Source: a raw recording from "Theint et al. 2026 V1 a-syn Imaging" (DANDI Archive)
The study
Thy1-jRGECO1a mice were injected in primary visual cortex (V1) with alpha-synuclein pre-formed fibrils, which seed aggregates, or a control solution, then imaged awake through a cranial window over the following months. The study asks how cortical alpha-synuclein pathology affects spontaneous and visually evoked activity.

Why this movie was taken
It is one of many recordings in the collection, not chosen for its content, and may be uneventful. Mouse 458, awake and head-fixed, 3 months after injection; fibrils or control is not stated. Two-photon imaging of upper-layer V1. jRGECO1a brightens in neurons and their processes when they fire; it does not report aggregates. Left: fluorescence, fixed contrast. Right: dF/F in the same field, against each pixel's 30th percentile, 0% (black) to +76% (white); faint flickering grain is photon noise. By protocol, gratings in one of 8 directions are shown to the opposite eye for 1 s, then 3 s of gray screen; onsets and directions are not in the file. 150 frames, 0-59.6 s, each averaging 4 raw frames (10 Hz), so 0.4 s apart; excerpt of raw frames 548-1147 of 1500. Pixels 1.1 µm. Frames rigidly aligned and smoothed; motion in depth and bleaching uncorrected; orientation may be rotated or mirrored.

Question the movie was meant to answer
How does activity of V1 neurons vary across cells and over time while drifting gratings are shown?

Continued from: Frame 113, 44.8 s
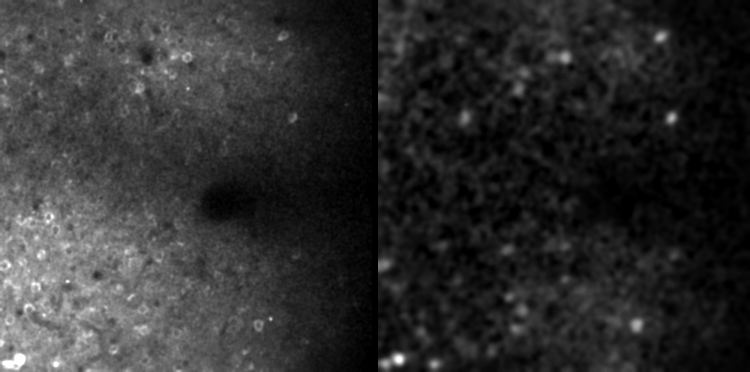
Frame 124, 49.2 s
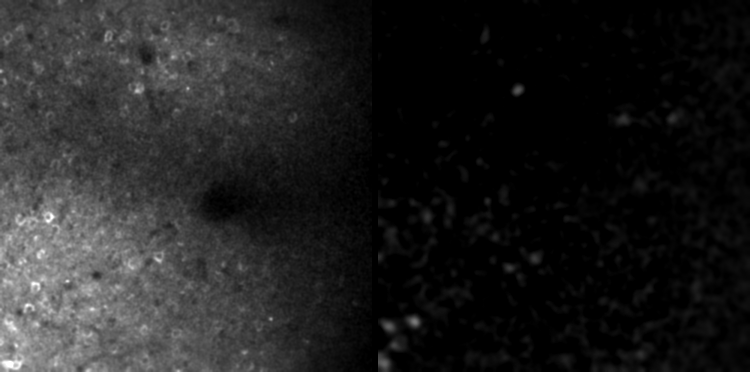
Firing shifts from one cell beside the dim tissue to a broad burst, before the population falls nearly silent. The soma beside the dim tissue strengthens at 45.6 s under raised neuropil, as indicator-poor tissue shows the step of added light at 45.2-45.6 s, then fades over the next second as activity passes to cells around the upper vessel. The filled cell of the upper pair is bright at 46.4 s, near-maximal at 46.8-47.6 s and weaker at 48.4 s, while its ringed partner stays weak, which favours partly independent firing in bursts.

At 47.6 s several somata beside the vessel light up in place. At 48.0 s the lower neuropil reaches its highest level of the recording so far and more neurons are active at once than at any earlier time, including very bright cells low in the field. This burst falls between the light steps, so it may be spontaneous, arousal-linked or a late stimulus response.

One soma beside the vessel peaks at 48.0 s and fades to a small residual at 49.2 s, slowly enough to imply tapering spikes. A low soma is bright at 48.0 and 48.4 s. By the end the upper field is at or below baseline, consistent with less shared input.

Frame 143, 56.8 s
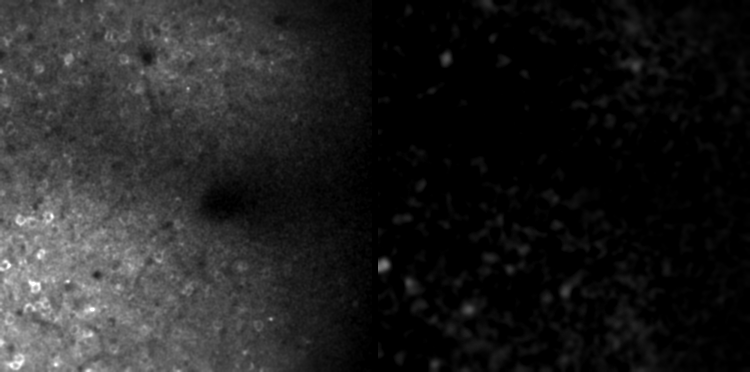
The population alternates between sparse firing and broad, weak activation, and its leading neurons keep turning over. At 49.6-50.0 s the lower neuropil rises with the next step of added light, and several low somata become bright at 50.0 s. At 50.4 s nearly the whole field has dropped to or below baseline and the same somata are fading remnants. The field then falls to about 14% below its usual level at 50.8 s.

The neuropil recovers by 52.0-52.8 s, mainly in the lower field, and peaks at 53.6 s with the light step of 53.2-53.6 s. It sinks at 54.4 s as a mid-field soma flares, and rises again at 55.2-55.6 s with many more active neurons. Rises tied to the light step fit stimulus-driven input; the one at 55.2-55.6 s, 2 s later, may be a second phase or spontaneous.

The upper neuropil stays lower than earlier in the recording, even when the lower field rises; a slow local optical change is possible.

In the bottom-corner pair, one cell is strong at 51.6 and 53.6-54.4 s, then its neighbour is near-maximal at 55.6 s, suggesting separate timing. By 56.8 s most leaders are quiet, but a soma at the edge away from the dim tissue, already raised at 55.6 s, remains active.

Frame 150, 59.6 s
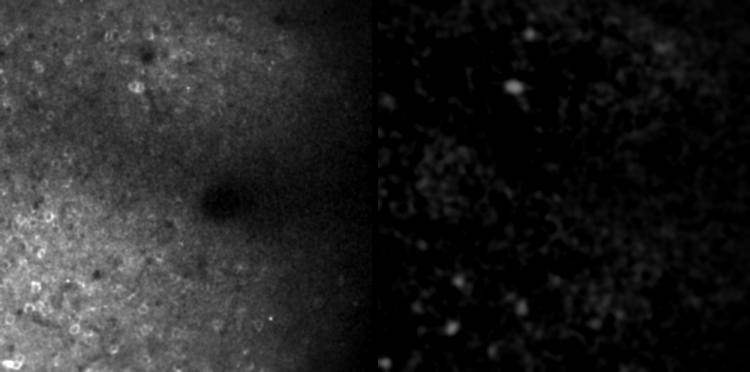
The population passes through another weak, shared rise and a near-silent phase, with a few neurons firing on their own schedules. As the neuropil rises at 57.2 s, an upper-field soma brightens faintly. It is strongly active at 57.6 s and keeps only a small residual at 58.0-58.4 s, which fits a burst of spiking followed by calcium clearance. A mid-field soma flares at 57.6 s and is weaker at 58.0 s, while a low soma stays modestly raised from 56.8 to 57.6 s. Indicator-poor tissue shows its step of added light at 57.2-57.6 s, still keeping the 4 s rhythm, so part of the diffuse rise is light from outside the tissue, probably the screen.

From 58.4 to 59.2 s almost the whole field is at or below baseline. The end of the added light accounts for some of the fall in the dim tissue, but the neuropil drops further than that, so shared input has probably fallen too. Against this quiet, a soma beside the vessel appears at 59.2 s and strengthens at 59.6 s, ahead of new low-field responders and a local neuropil patch. A bright low soma fades meanwhile. The turnover fits cell-specific firing late in the gray period, though grating directions are unknown and tuning cannot be read.

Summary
Layer 2/3-like pyramidal neurons in V1 combine shared synaptic input with cell-specific drive. Spiking lets calcium into the cell, jRGECO1a brightens, and in these mice the signal halves within about 110-180 ms once spiking stops (PMC6181368), so signals lasting seconds mean repeated firing. Over this minute the population moved between near silence and brief episodes in a few scattered somata, with leading cells changing from one to the next. The fullest episodes came around 0.8-1.2, 7.6, 12.8-13.2, 25.2, 29.2, 36.8 and 48.0 s; the deepest quiet around 11.6-12.0, 16.0, 43.2, 50.8 and 58.8 s. One low soma fired at 0.0, 4.0-4.8, 28.8, 31.2-33.6, 36.0 and 41.2 s. Activity did not run down in the lower field; the upper field settled about 5% lower in the last 10 s, perhaps optically. Vessels and inactive rings stayed sharp through the fast changes, so movement in depth explains little of them.

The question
The movie answers more than the missing stimulus log suggests. Tissue with almost no indicator brightens by a fixed amount every 4 s, in all 15 cycles (1.2-1.6, 5.6, 9.6 s and so on). This is added light, probably from the screen, and a black-screen recording of the same mouse two months later lacks it. Against this rhythm, neuropil was higher near 0.8-1.2 s of the cycle than 1.6 s later in all 15 cycles, by about 7% on average, with the added light removed. About a quarter of recurrently active somata (25 of 92, where chance predicts about one) held a preferred time in the cycle; none of 93 did with a black screen, and 52 of 118 did in another grating recording from this mouse. So gratings probably organise much of this activity, while many other responses follow no cycle. Where the light step sits relative to grating onset is unknown. Directions are missing, so tuning cannot be read, nor can one recording of unstated treatment show an effect of alpha-synuclein.

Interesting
1. Neurons prefer different times in the cycle and skip cycles. An upper soma fires at 2.0, 6.0, 14.0, 22.0 and 33.6-34.0 s and a low soma at 2.0, 14.0, 17.6, 34.0, 46.0 and 54.0 s, as or just after the added light ends, whereas others peak with the earlier neuropil rise. These may be onset and offset responses of direction-tuned cells; confident of the timing, less of the cause. The stimulus log would decide.

2. Neuropil and somata are partly uncoupled. Neuropil rises with few strong somata at 35.6 s, yet somata fire over quiet neuropil at 22.0 and 28.8 s. In mouse V1, neuropil responses to gratings are more reliable than those of neighbouring somata (PMC5519560), so input may often stay below spiking threshold; moderately sure. Glutamate imaging would test it.

3. Two adjoining upper-field neurons brighten together at 29.2, 36.8 and 44.0 s, but the filled cell leads at 39.2 and 47.6 s and the ringed one at 37.6 and 44.8 s. They may share some input while differing in tuning or excitability. Low to moderate confidence; tuning curves for both would help.

